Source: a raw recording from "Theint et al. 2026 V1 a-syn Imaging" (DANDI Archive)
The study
Lewy body dementias involve alpha-synuclein aggregates in cortical neurons and impaired visual perception. The authors inject primary visual cortex (V1) of Thy1-jRGECO1a mice with alpha-synuclein pre-formed fibrils, which seed aggregates, or a control solution, and image the awake mice through a cranial window over the following months.

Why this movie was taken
It is one of many recordings of spontaneous or visually evoked activity, not chosen for what it shows. Upper layers of V1, awake and head-fixed, 3 months after injection; which injection is not stated. Two-photon imaging of jRGECO1a, which brightens when neurons and their processes fire; it does not report aggregates. Left: fluorescence. Right: same field, rise above each pixel's 30th percentile (dF/F), black 0% to white +84%; faint flickering grain is photon noise. By protocol, gratings in one of 8 directions appear to the opposite eye for 1 s, then 3 s gray; onsets and directions are not in the file. Excerpt of 59.6 s, 150 frames, each averaging 4 raw frames taken at 10 Hz (about 0.4 s per frame), so brief events are blurred. Frames aligned in plane and smoothed; motion in depth remains, bleaching uncorrected. Pixels 1.1 µm; view may be rotated or mirrored.

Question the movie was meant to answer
Which cells or regions change in fluorescence during grating presentation, when, and how strongly?

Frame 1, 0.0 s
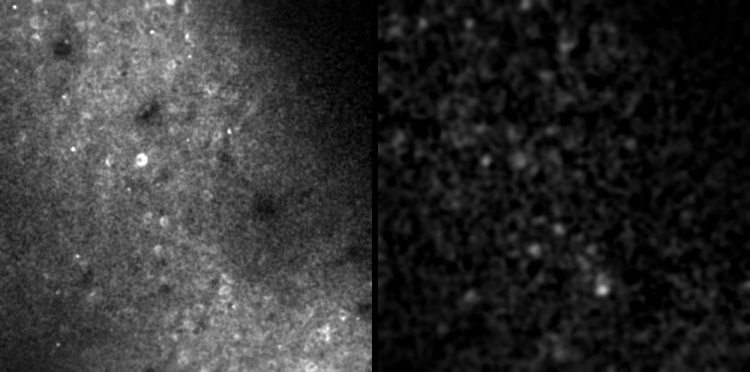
Upper-layer V1 pyramidal neurons, the main cells in which the Thy1 promoter drives jRGECO1a, fill this field. Their cell bodies appear as small rings because the indicator is largely kept out of the nucleus, and the haze between them is neuropil, the mesh of dendrites and axons. Vessels carry no indicator and probably account for the dark round gaps; the broad dark flank could be shadow from a larger surface vessel or poor optical access.

When a neuron fires, calcium enters through voltage-gated channels and binds jRGECO1a, which brightens within tens of milliseconds and fades over several hundred. In mouse V1 generally, many such neurons prefer particular grating directions, and running or arousal changes their gain. The experiment asks whether seeded alpha-synuclein alters this activity; aggregates themselves are not visible here.

At this moment the network is mostly quiet, with sparse firing. A neuron in the cluster of rings below centre is clearly above its baseline, and a few others nearby are weakly raised, while neuropil shows no broad rise. The brightest ring in the raw image is only modestly elevated, so its brightness probably reflects high indicator content or resting calcium more than current firing. Without stimulus times, this activity could be spontaneous or a decaying visual response.

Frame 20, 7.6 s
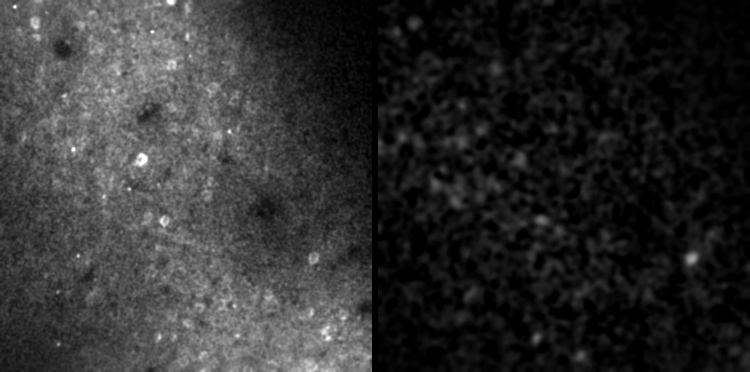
Activity stays sparse and passes between cells, and the first two broad neuropil rises probably mark gratings. The neuron that led at the start is back near baseline by 0.4 s, so it fired only briefly. By 1.2 s a different close neighbour is raised, and a neuron at the top edge rises much more strongly, probably a burst. The top-edge neuron decays by 4.0 s and rises more weakly at 5.2 s.

At 0.4–0.8 and again at 4.4–4.8 s even the nearly unlabelled dark flank brightens abruptly, by a step similar in absolute size to that in bright tissue. Stray light from the stimulus screen is the likeliest cause, since such contamination starts and stops almost at once (PMC12119086). Both top-edge rises follow these steps, which fits visual drive. Neuropil gains up to 14% at 4.8 s, far more than the step, so dendrites and axons were probably active too.

Broad dips follow at 2.4 and 6.8 s, about 11% below baseline at 6.8 s. Rings keep their pattern through them, so depth motion is an unlikely main cause; reduced firing or light absorbed by dilating vessels are alternatives. The neuron beyond the large dark gap, bright at 5.2 s and absent at 6.4 s, is bright again now.

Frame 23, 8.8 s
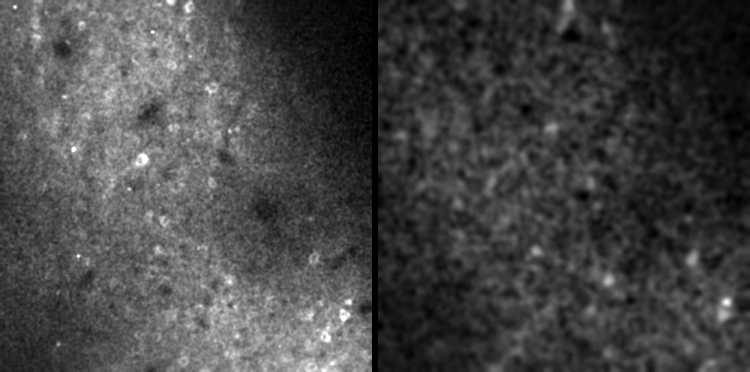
A small group of neurons fires first, then activity spreads into the neuropil. At 8.0 s three cells left of the large dark gap rise almost together, suggesting shared input, though chance overlap is possible. One stays high at 8.4 s and is weaker but visible now, as expected while calcium clears after a burst. Another drops out within one step, which is compatible with fast clearance: in anaesthetised Thy1-jRGECO1a mice the signal of V1 neurons halves in about 0.11–0.18 s (PMC6181368).

Now neuropil brightens by about 20% across most of the field, more strongly than at 4.8 s. The dark flank steps up at the same time, 4 s after its last step, so a grating has probably just appeared and drives many dendrites and axons together. The small group fired about 0.8 s earlier, before this step, so spontaneous activity explains it better. Most cell bodies barely exceed the background; the clearest are two adjacent neurons near the far lower corner. The pattern of rings is unchanged across the field, so a depth shift is not needed to explain the rise.

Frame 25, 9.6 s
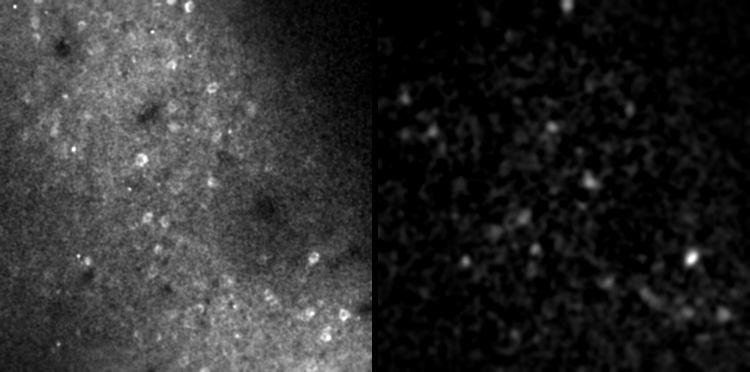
The shared neuropil signal collapses while firing remains concentrated in scattered neurons. Neuropil is still raised by about 16% at 9.2 s, though less evenly, and is back near baseline now. The flank's step also ends between these time points, so the grating has probably just gone off. The neuron beyond the large dark gap instead brightens through all three time points, to about +80%, and is now the strongest cell, so its firing outlasts or follows the shared input. Others follow different courses: one of the two adjacent far-corner neurons peaks at 9.2 s and has faded, as has a cell above centre. The cell just left of the gap that led the group at 8.0 s had been fading and brightens again now, probably through renewed firing. Such staggering could reflect different inputs or tuning, but stimulus direction is unknown.

A fall this quick needs no change of focus. Calcium signals in this mouse line halve within about 0.2 s (PMC6181368), and the pattern of rings across the field stays the same while neuropil falls. The 8.8 s brightening is therefore best read as mainly evoked neuropil activity plus a little stray light.

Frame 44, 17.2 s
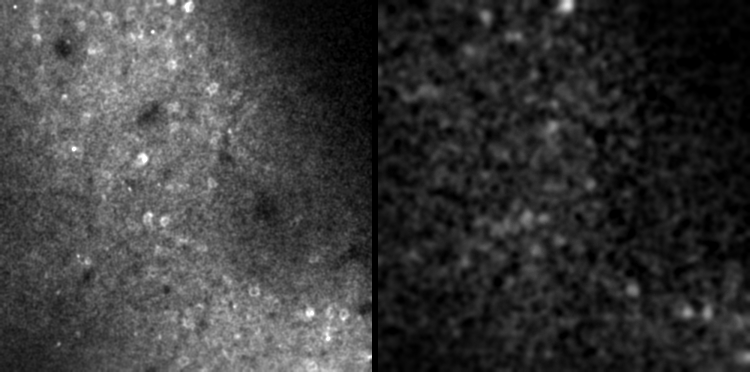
The network passes through a lull, then a burst of firing that begins with one probable grating, and now a weaker, more diffuse rise with the next. From 10.0 to 11.2 s most signal falls below baseline, although a neuron bordering the dark flank is strongly active at 10.8 s. Rings keep their pattern, so the lull is not mainly depth motion.

The flank steps up at 12.4–12.8 s, and several neurons rise with it: the top-edge neuron, one near the lower edge of the dark gap and others below centre. The neuron beyond the large dark gap peaks at 13.2 s, and the flank-bordering neuron fires again at 13.6 s, after the step has ended. By 14.8 s most have faded, as expected when a brief burst ends and calcium is cleared. Neuropil rises only about 9% this time, so the same stimulus class recruits the network unequally, perhaps because directions differ.

The flank steps up again at 16.4–16.8 s. Neuropil is raised by about 12%, with the top-edge neuron, two neighbours near the far lower corner and the cluster below centre. The steps so far recur every 4 s, matching the grating cycle. The brightest ring had climbed slowly to about +30% by 16.0 s, before the step, which may be its own activity.

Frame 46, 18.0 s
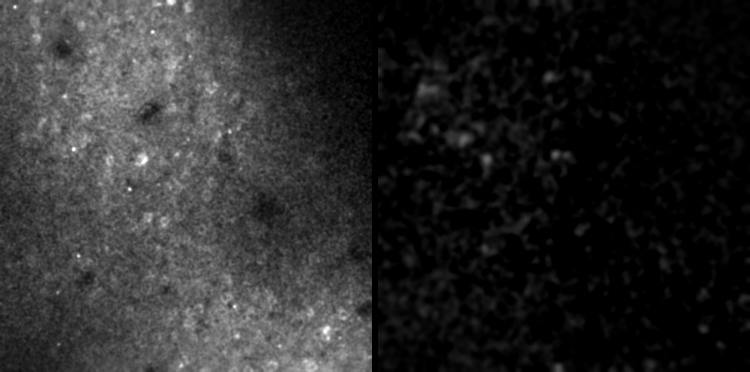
The weak shared rise ends in two steps once the probable grating is over. At 17.6 s neuropil is still raised by about 9%, mostly on the side away from the dark flank, while the two far-corner neighbours have lost most of their signal and the top-edge neuron has weakened. Calcium clearance after brief firing explains this well: the brighter neighbour fades over two steps from a filled soma to a faint ring at its resting level. A thin oblique streak beside the lower cluster, probably a dendrite, stands out only then; it could be active or briefly in focus.

Now neuropil falls to or below baseline almost everywhere, about 1.6 s after the flank's step began. The field's ring pattern is unchanged, so a general shift in depth is unlikely to be the main cause. Less firing after the stimulus, or dilating vessels absorbing light, could produce such a drop, and it does not prove network silencing. A few spots around the brightest ring and toward the near edge remain or newly appear weakly raised, probably neurons still firing.

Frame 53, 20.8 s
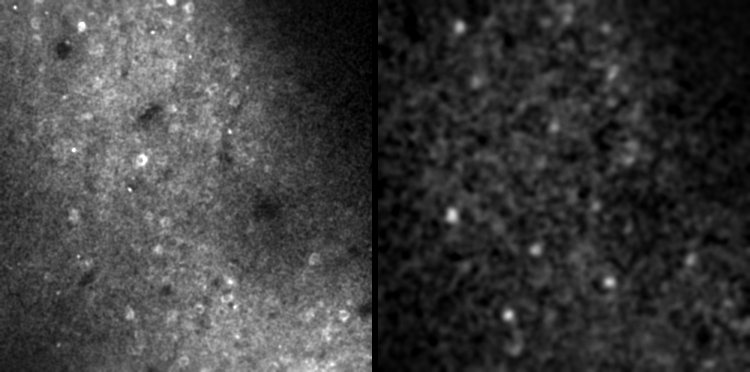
The network comes out of a second deep lull into a new, broad rise that draws in different neurons one after another. Through 19.2 s nearly all signal sits below baseline, by up to 11%, yet a neuron in the lower part of the field rises sharply at 18.8 s and fades, so firing did not stop. Neuropil is back near baseline by 20.0 s, when two neighbours beside the brightest ring light up and then drop within one time point, before any sign of a stimulus.

The flank steps up at 20.4–20.8 s, 4 s after its last step, so a grating has probably appeared. The neuron beyond the large dark gap is raised from 20.4 s, and now several scattered cells, mostly below centre, plus one near the top stand out while neuropil gains about 15%. Visual drive probably recruits cells with different tuning or delays.

The brightest far-corner cell dims just now, so a local shift in depth there is possible, but rings across the rest of the field keep their pattern. The broad rise is therefore mostly real activity, with a small addition of stray screen light.

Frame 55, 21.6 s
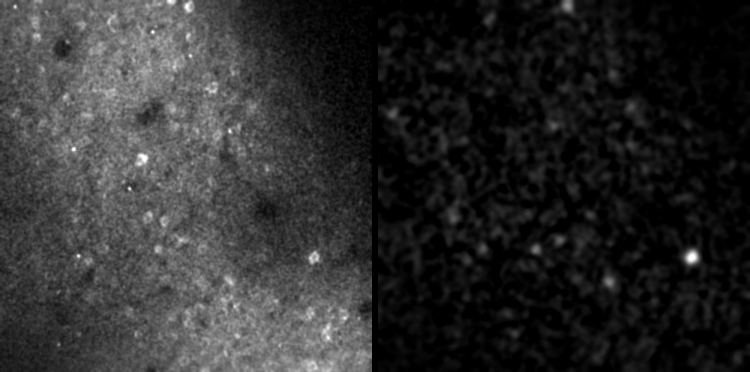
The shared rise ends, leaving firing concentrated mainly in one neuron. The neuropil signal drops at 21.2 s, as the flank's step ends, and is close to baseline now. The neuron beyond the large dark gap, at about +40% during the step, climbs in two steps to about +80% and is much the strongest cell. It probably fired a second burst. As at 9.6 s, its activity outlasts the shared rise and peaks just after the grating has probably gone off, which could reflect a slow, sustained or OFF response; the direction shown is unknown, so these cannot be told apart.

Other neurons fade at different rates. The cell at the far edge of the lower cluster dims gradually, while the neuron near the top and one low in the field vanish in one step. Both are possible without a change of focus, because calcium signals in this mouse line halve within about 0.2 s (PMC6181368) and a neuron that fires on fades more slowly.

The brighter far-corner cell returns without a dF/F rise, so a small local shift there remains possible. Similar rings elsewhere change little, which favours real firing in the dominant neuron.

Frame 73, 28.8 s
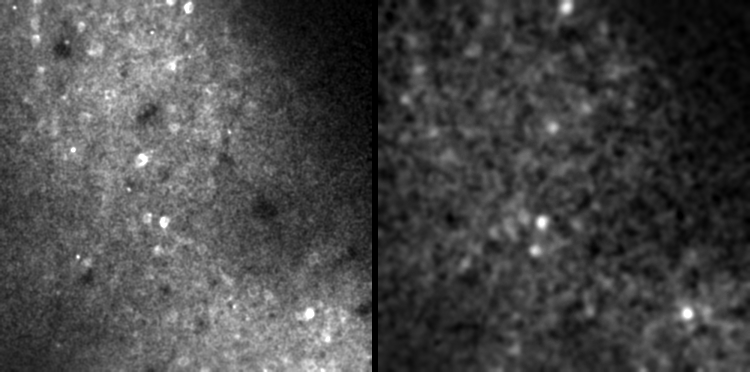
Firing passes through small groups and a weak shared response, drops into a deep field-wide dip, then gives way to a strong rise. The neuron beyond the large dark gap is near baseline by 22.8 s, as expected once its burst ends. Two neurons near the upper vessel gap rise then and largely fade by 24.0 s. At 24.0–24.8 s the flank steps up again, on the 4 s cycle, but neuropil gains only about 8%, so this grating probably drove the network weakly. The top-edge neuron and one below it follow at 25.2 s.

At 26.4 s signal falls about 17% below baseline, roughly 2 s after that step began. Ring brightness falls with neuropil and the ring pattern is kept, so depth motion is a poor explanation; suppressed activity or blood absorbing light could cause it. In mouse V1 generally, gratings also lower the fluorescence of calcium-insensitive GFP (PMC12119086).

Now neuropil rises by about 23%, with strong peaks in two lower-cluster neurons, one near the far corner and the top-edge neuron. The spacing of 4 s from the weak response fits visual drive. The strongest cells look filled because they are firing; a far-corner ring fades at the same moment, so a small local shift may add to changes there.

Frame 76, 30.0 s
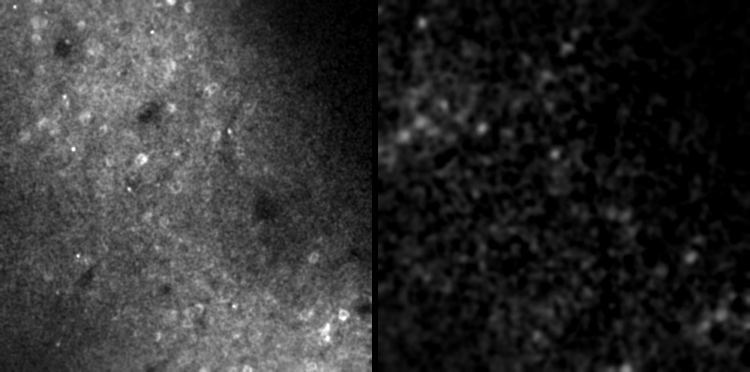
The shared rise is ending, and firing moves between neurons as it goes. Neuropil stays about 24% up at 29.2 s and 17% up at 29.6 s, longer than after earlier probable gratings. In the lower cluster, the neuron that led at 28.8 s drops to a faint ring by 29.2 s while its immediate neighbour, already raised, brightens sharply; the neighbour has faded by 29.6 s. The neuron beyond the large dark gap then peaks at 29.6 s, as neuropil falls. It also peaked about 0.8 s after the 8.8 and 20.8 s rises, so a delayed or longer-lasting response to shared input now looks more likely. It is only weakly raised now, though its ring remains visible, which fits calcium clearance after a brief burst.

The swap between neighbours is probably real sequential firing: a far-corner ring brightens in the same step, but with a dF/F rise of its own, and the ring pattern elsewhere is unchanged.

Most neuropil is now close to baseline, and the dark flank is slightly below it. A few neurons on the side away from the flank, raised since 29.6 s, and some in the far corner stay weakly active.

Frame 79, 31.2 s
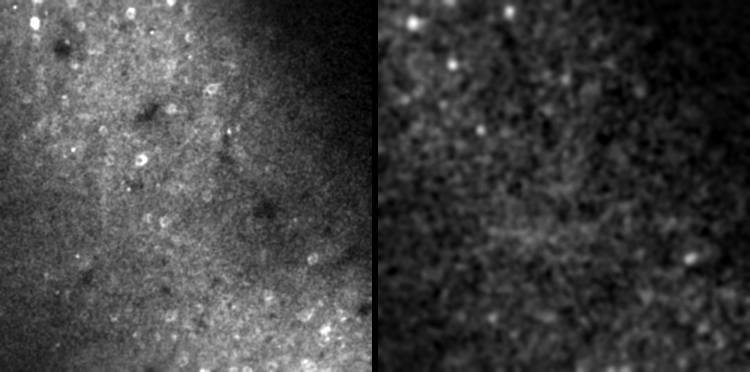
A second shared rise builds after a brief lull, led by a few sparsely firing neurons. At 30.4 s neuropil stays near baseline while a neuron beside the brightest ring and one above centre begin to rise. Both peak at 30.8 s, alongside a strong rise in the far corner, then lose their signal in one step. Calcium clearance may explain part of that loss, but several other rings also appear or disappear, so a depth shift probably contributes.

Now neuropil brightens widely, and a neuron by the upper vessel gap looks filled, having been only weakly raised at 30.8 s. The rise comes 2.4 s after that at 28.8 s, too soon for the next grating onset, so arousal, spontaneous shared activity, an OFF response or motion may be involved, and broad rises cannot be treated as stimulus markers.

The neuron beyond the large dark gap rises with the neuropil this time, which weakens the earlier idea of a consistently delayed response.

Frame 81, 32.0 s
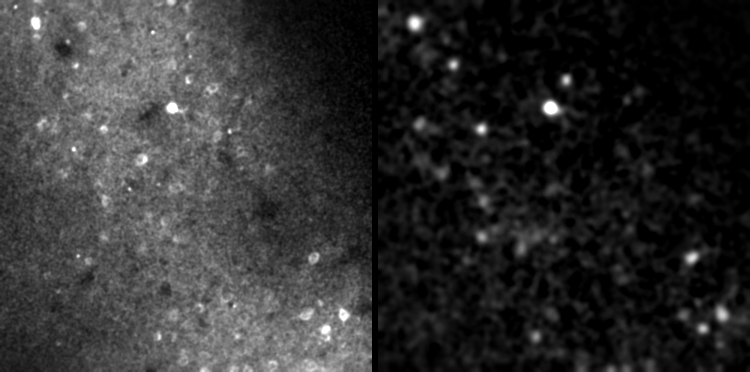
The shared rise ends, but firing in selected neurons strengthens. A neuron beside the oblique vessel gap above centre, a pale ring with little dF/F rise at 31.2 s, brightens sharply at 31.6 s and is now the strongest cell. Its ring was already in focus in the same place, and a short process, probably a proximal dendrite, now stands out beside it. Both favour a real burst, with calcium accumulating over at least two time points.

The neuron by the upper vessel gap and the one beyond the large dark gap stay raised as neuropil falls, while two far-corner cells stand out only now. These cells may receive longer-lasting or later input, perhaps because of tuning, or they may be firing spontaneously.

Neuropil is now near or below baseline, including in the flank. A top-edge cell vanishes at 31.6 s and rings below centre also fade, so a depth shift probably exaggerates the drop. It could also add to the far-corner rises.

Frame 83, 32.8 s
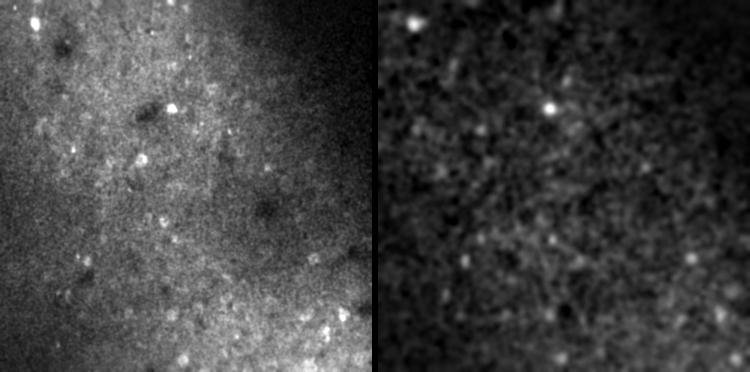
Long bursts carry on in a few neurons while a new shared rise begins. The neuron beside the oblique vessel gap stays close to the display limit at 32.4 s and is only slightly weaker now, with its short process no longer distinct, so it has probably fired for more than a second. The neuron beyond the large dark gap climbs through the preceding quiet period and peaks at 32.4 s. This build-up began before the new rise, so it is not a late response to a stimulus that has just started; longer-lasting or spontaneous input fits better. One cell in the lower cluster stands out only at 32.4 s and then disappears with its ring.

The background lifts at 32.4 s and more strongly now. The dark flank steps up too, 4 s after the 28.8 s rise, by more than its faint share of tissue fluorescence would predict. This points to stray screen light during a grating, added to a neuropil response of probably more than 10%. Added light also makes rings look softer without blurring them. Another ring and a thin process, probably a dendrite, appear below centre, so some local depth shift is possible as well.

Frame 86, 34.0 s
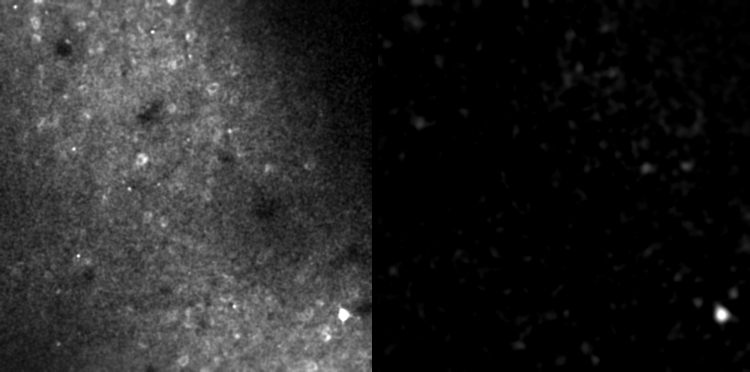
The rise grows into a shared event that recruits new neurons, then ends with firing concentrated in one cell. At 33.2 s neuropil peaks about 24% above baseline although the flank's own step is by then largely over, which favours real activity, probably evoked by the grating, over the added screen light seen at 32.4–32.8 s. A far-corner neuron jumps at the same time and stays very bright through 34.0 s with its soma filled, so it probably fires a sustained burst.

Two neurons between the large dark gap and the flank rise together at 33.2 s, stay raised at 33.6 s and are now faint. A neuron near the lower edge follows a similar course, which suggests shared input. The neuron beside the oblique gap fades over two steps while its ring remains, as calcium clearance predicts.

Now neuropil falls below baseline nearly everywhere. Many rings are sharp again, so refocusing may contribute, and this does not show network silencing.

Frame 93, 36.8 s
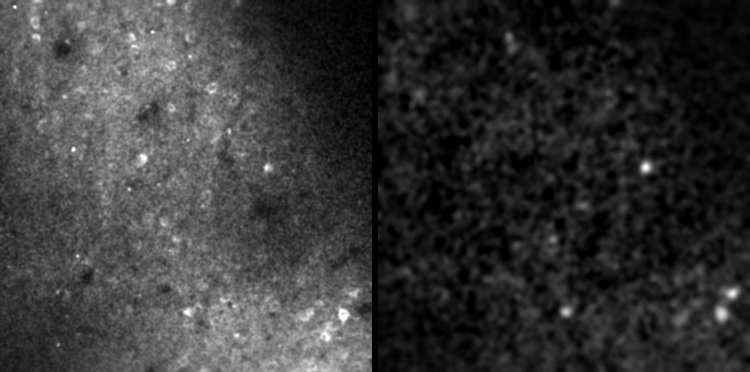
A burst ends, and after a deep lull the network rebuilds activity neuron by neuron before neuropil joins. The far-corner neuron drops sharply at 34.4 s and is a faint ring by 34.8 s, as expected once firing stops and calcium clears. Nearly all signal is then 16–19% below baseline, about 2 s after the flank's last step began. Rings dim with neuropil but keep their pattern, so depth motion is unlikely to be the main cause; lower activity or absorption by blood could be.

At 35.2 s the same neuron rises again with two close neighbours, suggesting shared local input in the absence of a probable stimulus. A lower-cluster neuron is active by 36.0 s. One of the two neurons between the large dark gap and the flank climbs from 36.4 s and is now at about +74%, its soma filled. Both it and the far-corner neuron also took part in the 33.2 s event, so common input may recruit them repeatedly.

Now neuropil rises by about 10%, and the flank has stepped up at 36.4–36.8 s, 4 s after its last step. A grating probably drives this rise and the gap-flank neuron, whose climb starts with the step. One far-corner neighbour has faded.

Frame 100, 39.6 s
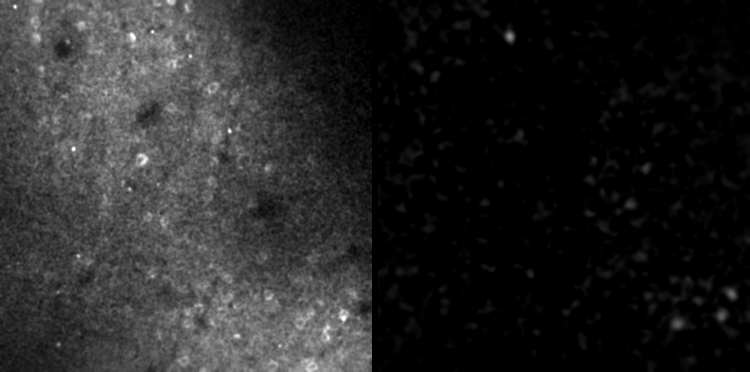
Firing passes from one neuron to a local group in the lower part of the field, then subsides. The neuron between the large dark gap and the flank stays strong through 37.6 s while neuropil fluctuates, so its burst outlasts the probable grating, which ended by 37.2 s. The bright far-corner neuron falls to about a quarter of its signal at 37.2 s, a loss that fast calcium clearance in this mouse line can explain (PMC6181368).

By 38.4 s that far-corner neuron is brighter than before, its soma filled, together with a near-edge neuron, one between it and the lower cluster, and close neighbours. Common input probably recruits them, since the near-edge neuron was already rising at 37.6 s. The gap-flank neuron has faded over two steps by then, as expected after its burst. Part of the group fades by 38.8 s, but the far-corner neuron stays very bright before dimming in steps, consistent with a longer burst and calcium clearance.

This group peaks 1.6 s after the 36.8 s rise, with no step in the flank, so a new grating does not explain it; a very late OFF response or spontaneous activity is possible. Now most signal is below baseline, yet many rings remain sharp and a neuron near the top stays raised, so silencing is not established.

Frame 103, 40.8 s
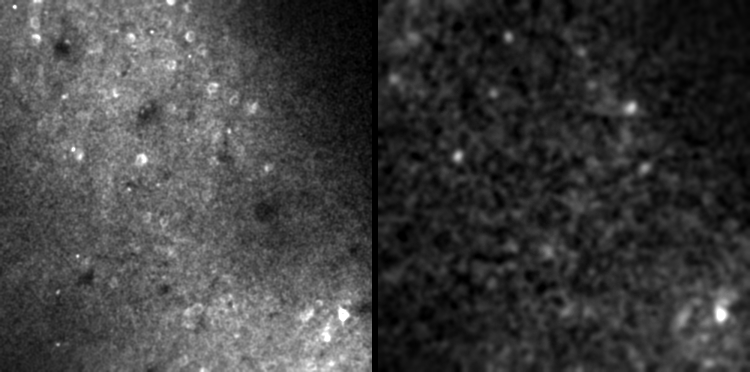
Firing restarts in a far-corner group before neuropil follows, and one neuron there keeps building through the transition. By 40.0 s the bright far-corner neuron, a close neighbour and a cell between them and the lower cluster rise together, suggesting shared local input. This precedes the flank's next step, at 40.4–40.8 s, so the group probably fires spontaneously. The neighbour fades and the in-between cell drops out by 40.4 s, but the bright neuron stays raised and is now at the display limit, its soma filled, so a renewed burst with accumulating calcium is likely.

Now neuropil brightens widely, by about 15% and most around that neuron. It comes 4 s after the 36.8 s rise and just after a large flank step, so a grating probably drives it, with stray screen light adding a little. New peaks include a neuron bordering the flank, with a faint process beside it, and one far to the side of the brightest ring.

Both new somata were indistinct before, which firing alone can explain, but the neighbour's signal is now elongated, so local displacement may exaggerate some changes.

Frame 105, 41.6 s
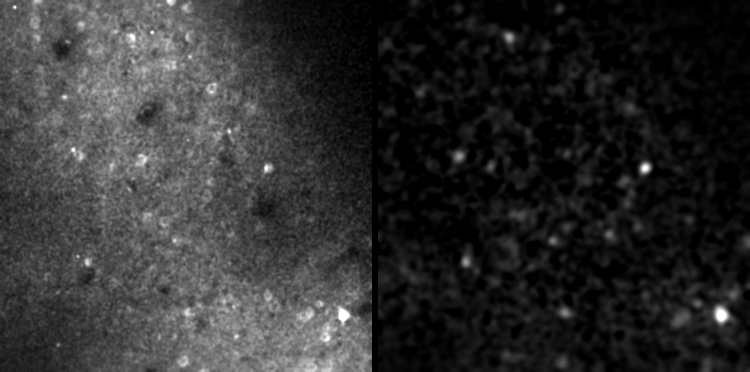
The shared rise collapses within 0.8 s, leaving firing in a few neurons with different time courses. Neuropil is already lower at 41.2 s, as the flank's step ends, and is now close to baseline, a fall that calcium clearance after a grating can explain. The bright far-corner neuron stays at the display limit throughout, so its burst outlasts the neuropil, though further accumulation of calcium cannot be judged. Its elongated neighbour and a small cell between them peak at 41.2 s and fade, suggesting brief local co-activation.

A neuron between the large dark gap and the flank, the same one that fired at 36.8 s, climbs from about +43% at 40.8 s to +73% now. It was already visible in the same place, which favours real firing with later or longer-lasting input. The flank-bordering neuron and the one far to the side of the brightest ring instead decay stepwise, as calcium clearance predicts.

A neuron beside a small lower vessel gap appears abruptly at 41.2 s and then weakens. It also rose at 9.2 and 29.2 s, each time near the end of a probable grating, so a visual response is more likely than a chance refocusing.

